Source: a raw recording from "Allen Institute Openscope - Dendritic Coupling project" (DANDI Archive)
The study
The authors image pyramidal neurons in visual cortex of awake, head-fixed mice, recording two depths at once with a dual-beam two-photon mesoscope, to ask whether coupling between apical dendrites and cell bodies depends on how well visual input matches predictions. Mice were habituated to Gabor-patch sequences and natural movies, whose patterns were violated in later sessions.

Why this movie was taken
It is one excerpt of many recordings, not chosen for what it shows, with regular sequences and no violations. Male mouse 690226 (Cux2-CreERT2;Camk2a-tTA;Ai93, 142 days old), lateromedial visual area; GCaMP6f in layer 2/3 pyramidal neurons, brighter when calcium rises. Left: nominal depth 41 µm, aimed at apical dendrites, may include upper somata. Right: 164 µm, aimed at cell bodies. Bright cells can ghost at the same spot in the other panel. Blank screen 0 to 9.8 s, then 'fixed' Gabor sequences to 50.1 s (four 0.3 s images, 0.3 s blank, every 1.5 s). Running speed is listed as 0 throughout. Motion-corrected and denoised by the authors; three raw frames (9.5 Hz) averaged per frame, about 0.32 s, so single images are poorly resolved. Contrast is fixed separately per panel; scale not recorded; view may be rotated or mirrored.

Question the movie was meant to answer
Which structures at each depth change in brightness, when, and is there any relation to the stimulus or between depths?

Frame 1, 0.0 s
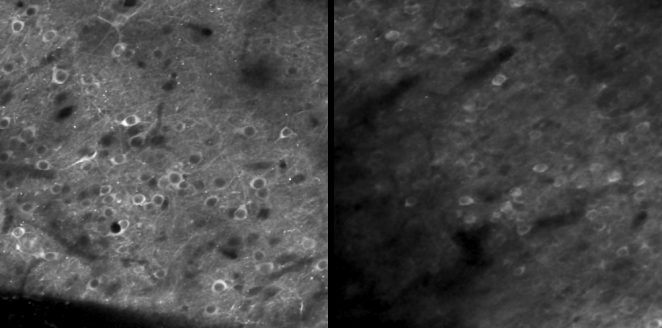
The pyramidal neurons of layer 2/3 in this lateromedial visual area gather feedforward input mainly on basal and proximal dendrites, while their apical tufts, reaching toward the pia, receive much of the feedback from higher areas. Other work shows that back-propagating spikes and dendritic calcium events can link the two compartments. The experiment asks how tightly they are linked when input matches expectation; here the mouse will see only the familiar Gabor sequences. GCaMP6f reports calcium entering during spiking, rising in roughly a hundred milliseconds and decaying over several hundred, so a 0.32 s frame blends neighbouring spikes.

For now the screen is blank and the mouse is stationary. The shallow plane holds many cell bodies, seen as cytoplasmic rings around nuclei that exclude the indicator, set in a felt of fine processes with a few traceable dendrites. It therefore samples upper layer 2 as well as dendrites, and its somata need not belong to the same cells as those below. The deeper plane shows sparser, dimmer somata, including a small cluster in the close-up, between dark bands that are probably blood vessels or their shadows. Some cells are brighter, but one frame cannot separate recent firing from high resting indicator.

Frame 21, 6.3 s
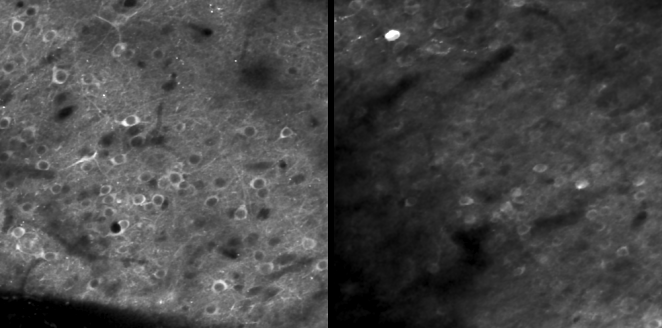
With no stimulus on the screen, the network is still active: layer 2/3 neurons fire sparsely, driven by ongoing cortical input. In the deeper plane, different somata brighten and fade within a second or two. The cell bright beside a vessel at the start is near background by 0.9 s, so it had probably just fired. Near 3 s three neighbouring somata light up together; two fade, but one stays intensely bright through 6.3 s. GCaMP6f decays too fast for one burst to explain that, so this cell is probably firing repeatedly. Another deep soma shows a different pattern, two separate bursts peaking at 4.1 and 6.0 s with a partial decay between them.

In the shallow plane most somatic rings hold steady, suggesting resting indicator rather than spiking. The brief events are in processes: near 2.2 s several dendrite stretches and scattered puncta flash together and are gone by 3.2 s. Back-propagating spikes or local dendritic events could both do this. At 4.4 to 4.7 s a beaded string lights up, probably an axon with boutons, and a few deep puncta brighten with it at other positions. The persistently bright deep soma has no equally sustained partner above, but its dendrites may run elsewhere or outside the plane, so coupling remains unresolved.

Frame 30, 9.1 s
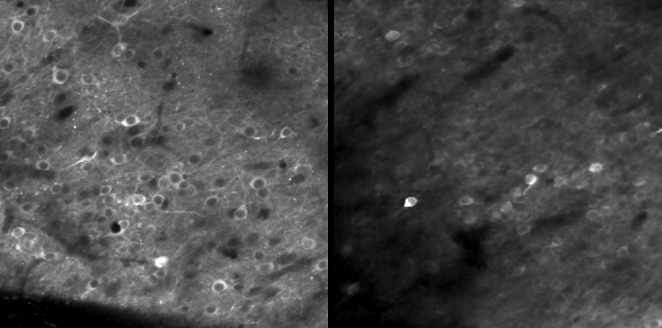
Still without a stimulus, firing passes to a new set of cells. In the deeper plane, the cell that was bright since about 3 s declines over the next two seconds, as expected once repeated firing slows or stops. A soma to the lower left brightens from 7.6 s to 9.1 s, so its spiking is probably adding calcium faster than it clears. A second soma brightens from 8.2 s along with the process attached to it. Such paired signals fit spikes invading a proximal dendrite, but the frames are too slow to show direction.

A dendrite beside a vessel begins to brighten at 6.9 s, peaks near 7.2 s and is gone by 8.2 s. A soma roughly in line with it peaks slightly later, at 7.6 s, but no continuous process joins them, so this may be coincidence.

In the shallow plane, upper cells fire too. Two separate somata brighten together for a moment at 6.9 s. One of them then flares much more strongly, rising from 8.5 s and still climbing at 9.1 s, so it was active twice. It has no bright counterpart at the same spot below, which argues against a ghost.

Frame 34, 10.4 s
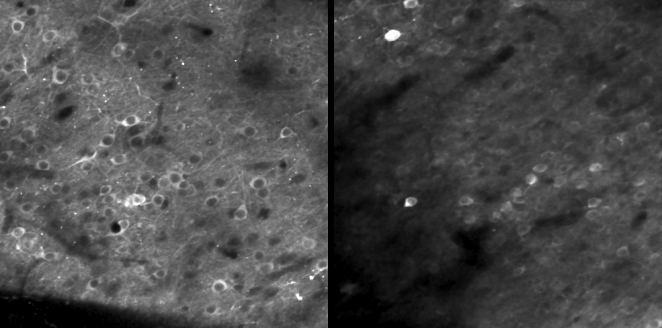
A brief rise in activity at both depths peaks just before the first Gabor sequence starts at 9.8 s, so ongoing cortical drive rather than vision produced it. At 9.5 s four deep somata are bright together: the two that had been firing, and two that rose only at 9.1 to 9.5 s. A tight group of shallow somata has also been rising since 9.1 s and peaks at 9.8 s. The shallow dendrite stretches that flashed near 2.2 s flash again from 9.5 s and have largely faded by 10.4 s. Shared input could bring these cells up together, but no connection is visible. All four deep somata then dim, as does the attached process, as expected when spiking slows and calcium clears.

After onset, the deep soma that fired for so long on the blank screen, now near rest at 9.8 s, jumps at 10.1 s and is brighter still at 10.4 s, when a neighbour at the field edge also lights up. That timing fits a visually evoked burst, but these two cells also lit together near 3 s on the blank screen, so repetition at the 1.5 s sequence interval would be needed. At 10.4 s other shallow dendrites flash near one edge and elsewhere. They overlap with the deep rise, but no visible process links them, so coupling is unproven.

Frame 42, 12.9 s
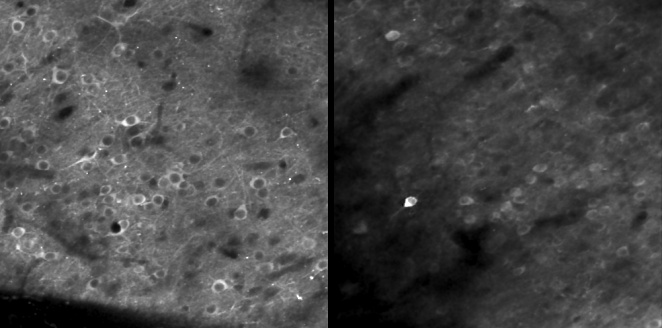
Layer 2/3 firing keeps changing hands as sequences begin at 11.3 s and 12.8 s, with little sign that somata lock to them. The deep soma that jumped at 10.1 s stays intense through 11.3 s, so it was probably still spiking, then fades through 12.9 s. It shows no new rise after the second onset, weakening the visually evoked reading. The lower-left deep soma that first fired on the blank screen dips and recovers twice, at 11.7 s and again at 12.9 s, when a thin process attached to it is lit. Beaded fine processes in the deep plane brighten around 11.3 to 12.0 s and largely clear by 12.6 s, when a different soma and nearby process light up briefly.

In the shallow plane, the tight somatic group remains bright until about 11.3 s, then dims by 12.0 s. The better stimulus candidate is a branched dendrite: bright at 10.4 s, dimmer at 10.7 s, dark at 11.3 s, and bright again at 11.7 to 12.0 s, about half a second after each onset. Two repeats could be chance, so further flashes at the same delay are needed. No matching soma flashes twice below.

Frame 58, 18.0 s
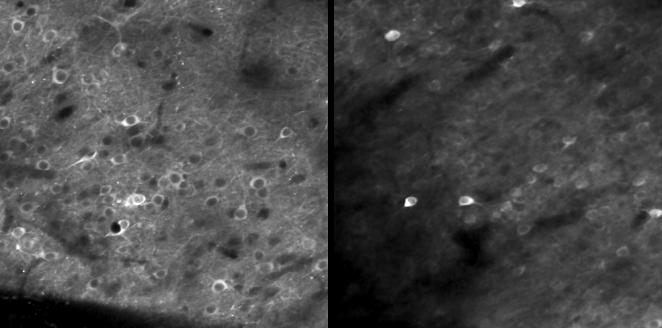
Deep neurons fire in bouts that recur, with no fixed phase to the 1.5 s sequences. The lower-left soma peaks at 13.2 s, fades by 15.4 s, then recovers by 17.0 s, so it probably resumed spiking. Two neighbours at the field edge fire in turn: one is bright at 14.5 s and back to rest by 16.1 s, and the cell next to it lights at 16.7 s and again at 18.0 s. A further deep soma starts rising at 15.1 s and is already at its peak by 15.8 s, when the next sequence begins, which argues against simple visual triggering of that cell.

The strongest burst is in a soma quiet through 15.8 s and intense at 16.4 s, with two proximal processes lit. By 17.0 s the processes keep about a third of their gain while the soma keeps most of its own, consistent with faster calcium clearance in thin dendrites, though display saturation of the soma exaggerates the gap.

Above this cell, a tight shallow somatic cluster stays quiet at 16.4 and 17.0 s but flares by 18.0 s as the deep soma declines. That mismatch argues against ghosting and synchronous coupling. The branched dendrite skips the sequence begun at 12.8 s and flashes only faintly at 14.8 s, 0.5 s after an onset. That is the same delay again but weak and irregular, so locking remains open.

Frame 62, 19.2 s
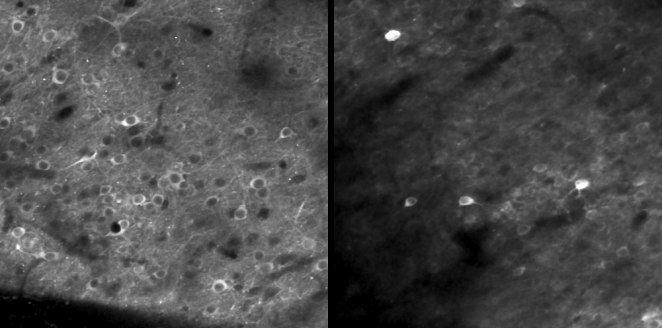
The deep soma that burst twice on the blank screen, at 4.1 and 6.0 s, becomes intensely bright within one frame, and several thin processes leaving it light up too. A rise that steep suggests a burst of spikes, with calcium entering the soma and proximal, probably basal, dendrites together. The jump falls between 18.9 and 19.2 s, soon after the 18.8 s sequence onset, a plausible visual latency. The soma had already crept up between 18.3 and 18.9 s, however, and it fired before without any stimulus, so this event does not establish locking. Fine neuropil nearby brightens slightly by 18.9 s, perhaps reflecting shared local input.

Other deep cells follow their own courses. The upper-left soma keeps climbing from 18.0 to 18.6 s, before the onset, and then stays bright, so its firing probably began independently. Two field-edge cells and a small process-bearing cell fade, as expected when spiking slows.

In the shallow plane, the tight cluster dims by 18.6 s. A short oblique dendrite is faintly lit at 18.6 to 18.9 s and brightest at 19.2 s. Its small early rise accompanies the deep cell's own slow creep, so the order of the two cannot be resolved, and no process joins them.

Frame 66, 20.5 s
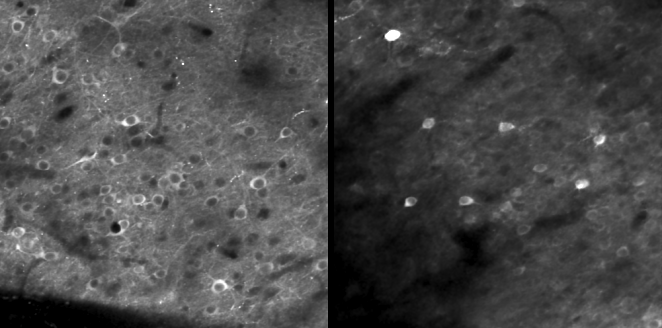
Activity spreads to several new deep cells within about a second, while the cell that burst at 19.2 s winds down. Its processes lose most of their signal by 20.2 s, while the soma declines more slowly and has dimmed by 20.5 s, consistent with slowing spikes. A weaker soma appears at 19.5 s and fades as its neighbour brightens at 20.2 s, just before the 20.3 s sequence onset, so that onset did not start it. Two more flare by 20.5 s. One had only a small separate bump near 19.9 s, and the other had barely begun at 20.2 s, so their main rises straddle the onset and cannot be assigned to vision or to ongoing activity.

From 19.9 s, fine structures brighten in both planes and persist to 20.5 s. In the shallow plane these are the dendrite stretches and puncta that flashed near 2.2 and 9.8 s; such repeated joint flashing suggests one neuron's branches or a tightly driven group. In the deep plane, beaded strands light that had also lit at 6.3 s. Neither set joined the other on those earlier occasions, so this overlap may be chance. No parent soma is visible. The short oblique shallow dendrite meanwhile fades.

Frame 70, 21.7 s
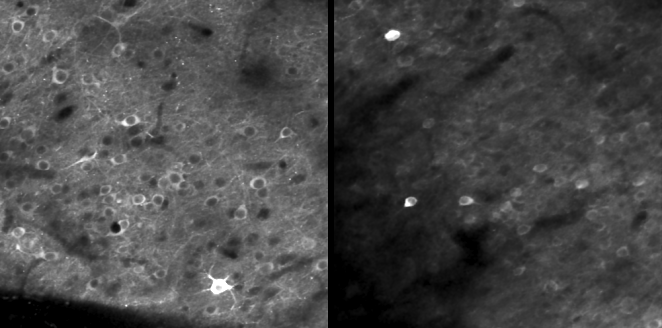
A neuron in the shallow plane builds up a strong, sustained calcium signal while several recently active deep cells fall quiet. Its soma, slightly raised since 19.5 s, climbs each frame from 20.5 s, and several dendrites around it become visible from 21.1 s and are brightest at 21.7 s. That gradual rise suggests repeated spiking whose calcium outpaces clearance, with back-propagating spikes probably filling the proximal dendrites. It is still growing late in the sequence begun at 20.3 s, so it is not a brief onset response. A faint outline now appears at the same spot in the deep plane, most likely a ghost rather than coupling.

Another shallow soma flares at 20.8 s with a thin oblique dendrite, and both have largely faded by 21.1 s, consistent with a brief burst. Below, one of the newly active somata keeps rising to 20.8 s and then falls with three others at different rates, so their bouts end separately. The lower-left cell instead doubles its signal by 21.1 s and the upper-left cell stays intense, so both probably keep firing. The beaded strands at both depths fade largely by 21.1 to 21.4 s.

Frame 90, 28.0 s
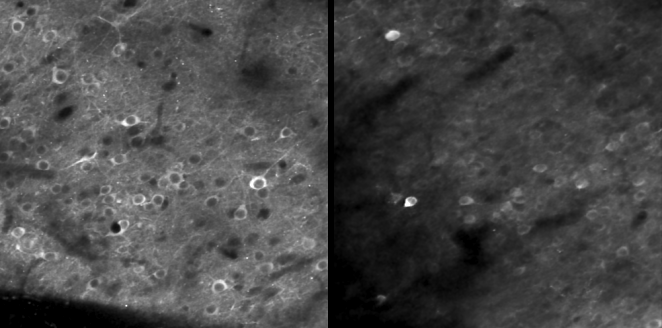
The long shallow bout ends, and its cell body and dendrites lose calcium nearly together. That neuron is still intense at 22.7 s; by 23.6 s both compartments have fallen to roughly a third of their gain. The soma looks longer-lived only because its brightest part saturates the display. A rebound in soma and proximal dendrites at 24.9 s suggests a short second burst, after which only the resting cytoplasmic ring remains. This joint rise and fall is expected if back-propagating spikes load the dendrites.

Below, the upper-left cell quiets by 24.0 s as a neighbour peaks, then fires in short bouts peaking at 26.8 s and again from 28.0 s. The lower-left cell dips by 26.2 s and recovers at 26.8 s. The cell that burst at 19.2 s fires a weaker burst at 27.1 s.

The shallow dendrite stretches seen at 20.2 s flash again at 23.0 s. A shallow soma beside a dark gap bursts at 26.2 s with its dendrites. At 26.8 to 27.1 s beaded strings light at both depths, the same ones that lit together at 4.4 to 4.7 s. They lie at different places in the two planes, so they are not ghosts, and they suggest a branching axon or shared drive.

The shallow soma that flared at 20.8 s brightens at 27.4 s and again at 28.0 s with its oblique process. The first rise precedes the 27.8 s onset.

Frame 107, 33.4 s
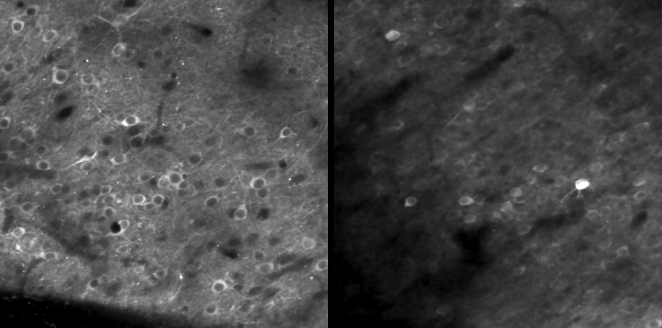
Firing passes from one deep neuron to the next, each with its own rise and decay, rather than the population answering every sequence together. The upper-left soma intensifies by 29.9 s, stays so through 31.5 s and then dims, probably a renewed spike train ending. The lower-left cell declines to 29.9 s, rebounds at 30.3 s and is near rest by 31.5 s. A cell with a short process starts rising by 29.9 s and is already at its peak at 30.3 to 30.6 s, before the 30.8 s onset, so that onset cannot have driven it. Two close neighbours flare together at 31.5 s, perhaps through shared input, and have mostly faded about a second later.

By 33.4 s the deep neuron that burst at 19.2 s and more weakly at 27.1 s is intense again, with proximal processes lit, as expected when a strong burst invades its dendrites. The shallow soma nearly above it, which flared at 28.0 s, is now at rest, so the two show no synchronous coupling. Another deep soma lights weakly with a thin dendrite.

Deep beaded strands light from 28.4 s, are brightest at 29.0 s and largely clear by 29.9 s, without a matching shallow event. One shallow soma flares at 32.5 s and is over by 33.4 s.

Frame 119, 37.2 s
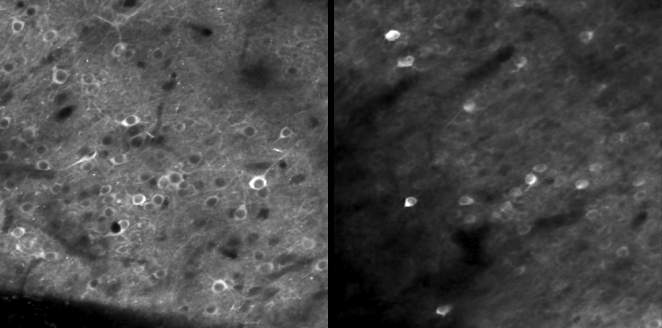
Firing again passes among separate deep neurons, and where a proximal process can be seen, it clears sooner than its cell body. The soma that burst at 33.4 s declines by 35.3 s, when a previously faint cell flares together with a straight process. By 35.9 s that process keeps about 40% of its gain and the soma about 80%, as expected if thin dendrites clear calcium faster. A cell at a vessel's end repeats this: both parts are bright at 36.6 s, and by 37.2 s the process has lost three quarters of its gain and the soma less than half. A soma at the field edge is intense from 35.6 to 36.6 s.

The lower-left cell flares at 34.0 s and again near 37.0 s, but both rises begin just before the 33.8 and 36.8 s onsets, and none follows the one at 35.3 s, so these flares are not visual responses to onset.

In the shallow plane, the dendrite stretches and puncta that flashed at 20.2 and 23.0 s flash together again around 35.0 to 35.3 s, without an obvious deep match. The soma that flared at 28.0 s peaks at 35.0 s, dips, then peaks with its oblique process at 37.2 s while the deep cell nearly beneath stays dim, so these two neurons fire independently here.

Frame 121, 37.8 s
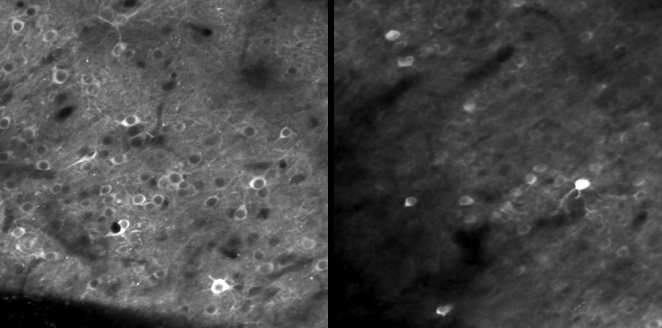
The deep neuron that burst at 19.2 and 33.4 s fires another strong burst. Its soma brightens by 37.5 s with a proximal process already visible, and by 37.8 s it is intense, with several branching processes filled around it. Spikes invading its proximal, probably basal, dendrites would load both compartments this way. The shallow soma nearly above it moves the opposite way, dimming by 37.8 s as its oblique process disappears. This mismatch argues against ghosting and simultaneous coupling, but the short lag tempers the earlier claim of independence; one sequence could be chance.

The shallow neuron that held a long bout from about 20.5 s is only slightly raised at 37.5 s, then flares with short dendrites by 37.8 s. Its rise overlaps the deep burst, so shared input is possible. It stayed at rest during the deep cell's 27.1 and 33.4 s bursts, however, and no connection is visible. Both rises come late in the sequence begun at 36.8 s, perhaps tied to a later Gabor image, but only repetition could show that. Most other deep cells fade, including the upper-left one.

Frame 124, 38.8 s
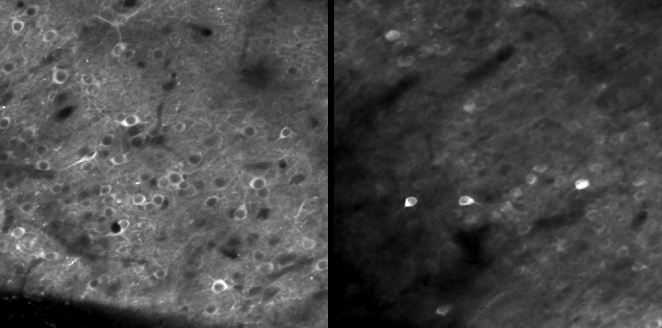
The deep neuron's latest burst winds down, and its dendrites again lose calcium signal before its soma. The branching processes fade through 38.1 and 38.4 s and are nearly gone by 38.8 s, while the cell body is still bright. Two other deep cells take over. One, with a thin tapering process, starts rising by 38.1 s, just before the 38.3 s onset, and both are brightest around 38.4 s. That early start favours ongoing network input over a response to this onset.

A star-shaped patch of short processes also appears in the deep plane at 38.1 s, peaks near 38.4 s and dims by 38.8 s. It is probably dendrites radiating from a soma just outside the plane.

In the shallow plane, the soma that flared at 37.8 s declines with its dendrites. At 38.8 s a straight dendrite segment and separate fine strands light up, about half a second after onset. The segment is the short oblique dendrite that lit weakly at 19.2 s. The timing suits visual drive, but the dendrite stays dark after nearly all other onsets and has no visible deep partner.

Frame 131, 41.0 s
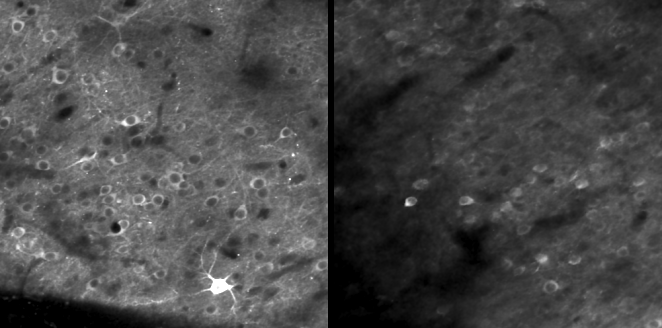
The shallow neuron that had been declining fires a much stronger bout. Its soma is fairly steady through 39.7 s, climbs by 40.3 s, and by 41.0 s is so bright that it saturates the display and its nucleus can no longer be made out. Dendrites become visible progressively farther out, probably as repeated spikes back-propagate and calcium accumulates; the frame rate is too slow to measure that spread. The rise is detectable within about half a second of the 39.8 s onset but keeps growing, so ongoing drive is more likely than a brief onset response. The faint ring now at the same spot below is best read as a ghost, and its dark centre suggests the nucleus still excludes indicator.

The straight shallow dendrite peaks at 39.1 s and has nearly faded by 40.3 s, a brief event separate from this bout. A string of puncta, probably axonal boutons, appears at 39.7 s, before the onset, and strengthens by 40.3 s.

Below, the deep neuron that burst at 37.8 s winds down, while a soma with a short process brightens by 40.3 s, overlapping the shallow bout without any visible connection.

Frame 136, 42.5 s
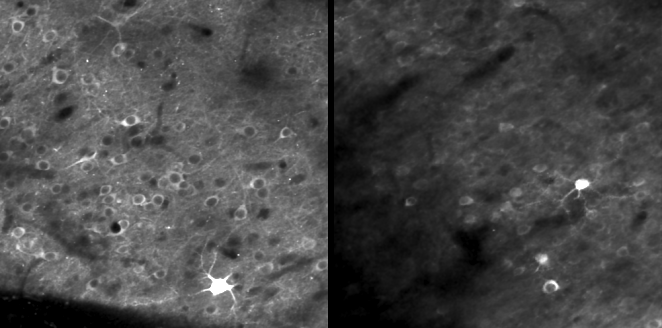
The deep neuron that burst at 33.4 and 37.8 s fires what is probably another high-frequency burst. Its soma is flat at a low level through 41.9 s, brightens at 42.2 s as a short process appears, then becomes intense at 42.5 s with several branching, probably basal, dendrites filled by calcium. The rise comes about 0.9 s after the 41.3 s onset, so drive by the last Gabor image is possible but unproven. No shallow process lights with it.

The shallow neuron keeps up its bout. Its soma saturates the display, but the ghost ring beneath it still follows it: the ring grows from 41.0 s to about 42.2 s and holds at 42.5 s. Calcium in the soma therefore probably kept building for more than a second after the display reached its limit. The farther dendrites begin to dim by 42.5 s, so the spike rate may already be slowing.

Two other deep somata flare together at 41.3 s, but both were already rising at 41.0 s, so that onset did not start them, and they fade. A deep soma and a shallow cell with a short process light at 41.9 s, far apart, with no visible link.

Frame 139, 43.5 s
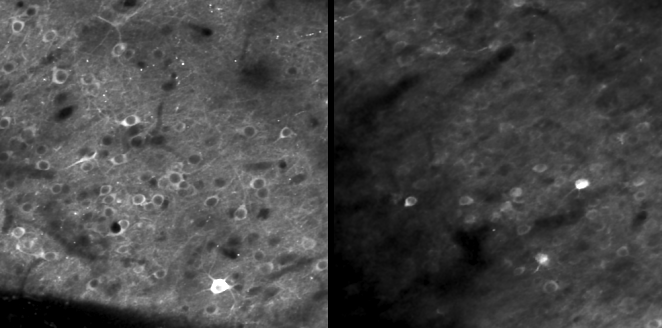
Both large bouts wind down. In the deep burst cell, the finer and more distant branches fade first; by 43.5 s only a trace of the proximal process remains while the soma is still intense, suggesting firing has slowed and thin dendrites clear calcium sooner. The shallow neuron's dendrites also retreat, and by 43.5 s its darker nucleus starts to reappear. The deep ring at the same spot starts dimming at 42.9 s, while the shallow soma is still saturated, as a ghost would if it reported a decline that saturation hid. Ring and dendrites fall almost in step, each losing more than half its gain by 43.2 s, so in this cell soma and dendrites probably clear at similar rates.

A beaded shallow string, probably an axon with boutons, lights by 42.9 s, and deep puncta light in the same frame; both persist through 43.2 s and weaken by 43.5 s. These are the same structures that lit together at 4.4 to 4.7 s and 26.8 to 27.1 s. They lie at different places in the two planes, so ghosting cannot explain them. A branching axon, or axons sharing input, could. The first rise is too close to the 42.8 s onset to credit confidently to vision, and the first joint flash came on a blank screen.

The lower-left deep soma, at rest at 42.9 s, brightens through 43.5 s. Its timing suits visual drive, but one rise cannot establish it.

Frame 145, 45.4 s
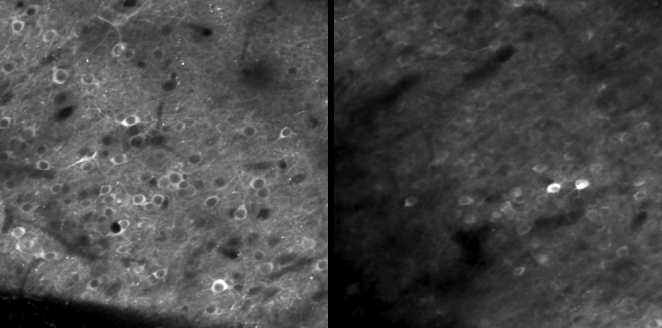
Two nearby deep neurons end this interval with strong calcium signals, while earlier bouts wind down. One soma, inconspicuous through 44.8 s, brightens at 45.1 s and is intense at 45.4 s, probably from a burst. Its neighbour, the cell that burst at 42.5 s and had been fading since 43.5 s, rebounds at 45.4 s with a short process lit, so it probably resumed spiking. Shared input is plausible, but the first cell was quiet during the neighbour's earlier bursts. Both rise late in the sequence begun at 44.3 s. For the neighbour, this resembles its 37.8 and 42.5 s bursts, about 0.7 to 1.1 s after onset, so a late Gabor image could contribute; it also burst on the blank screen.

The left deep soma peaks near 43.8 to 44.1 s and then decays. Another soma at a vessel's end, with its process, flashes at 44.1 s alongside two brief shallow somatic flares; all precede the 44.3 s onset, favouring ongoing activity.

The large shallow bout ends: its dendrites disappear and its soma returns to a bright cytoplasmic ring. The deep ring at the same spot fades with it, further supporting a ghost. Shallow puncta also largely clear.

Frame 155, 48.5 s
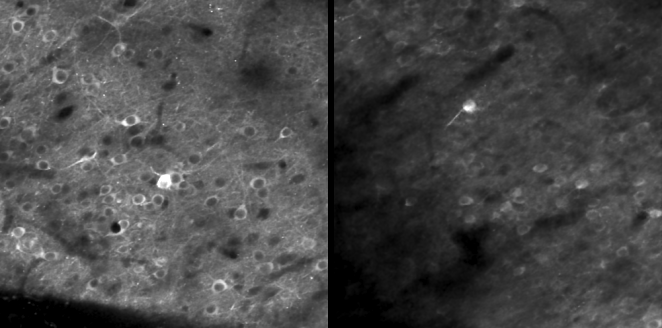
A deep neuron with a single straight process starts a sustained bout. Nothing shows there at 46.3 s, but soma and process are lit by 47.0 s, hold through 47.9 s and brighten again by 48.5 s. Because the process stays lit with the soma, unlike in the fading bouts, the cell is probably still firing repeatedly. It starts before the 47.3 s onset, which cannot have triggered it.

The two deep neighbours bright at 45.4 s separate: one nears rest by 46.3 s, while the other stays intense until then and dims from 47.0 s. Any shared input therefore did not set how long each fired.

In the shallow plane, one soma flares at 46.0 to 46.3 s and is quiet by 47.0 s. A soma in a tight group, at rest at 47.9 s, is intense with short dendrites by 48.5 s, probably from a burst. It has no bright counterpart directly below. It overlaps the deep cell's re-brightening and comes late in the sequence, but one coincidence shows neither coupling nor visual drive.

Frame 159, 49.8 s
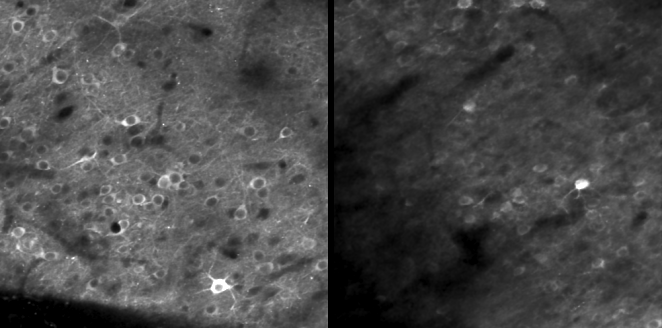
Two neurons, one at each depth and far apart across the field, fire strong bursts almost together. The deep one is the cell that burst at 42.5 and 45.4 s: its soma holds a low signal through 49.5 s, then becomes intense by 49.8 s with branching proximal processes filled. The shallow one is the cell of the long bout that ended near 44 s: its soma brightens slightly by 49.2 s, then flares with several radiating dendrites, as expected if spikes invade them. They lie at different places, so neither is a ghost of the other; the faint brightening directly below the shallow soma probably is one. Shared input is possible, but the shallow cell stayed quiet at the deep cell's 27.1, 33.4 and 45.4 s bursts, and no link is visible. Both rises come about a second after the 48.8 s onset, so a late Gabor image could contribute, though one coincidence proves little.

The deep cell with the straight process now winds down, its process fading before its soma, so the sustained firing suggested at 48.5 s has probably slowed. The shallow burst in the tight group is largely over by 49.2 s. A deep soma near a vessel's end, faint at 48.8 s, peaks at 49.2 s and fades, a brief event beginning too close to onset to credit to vision.

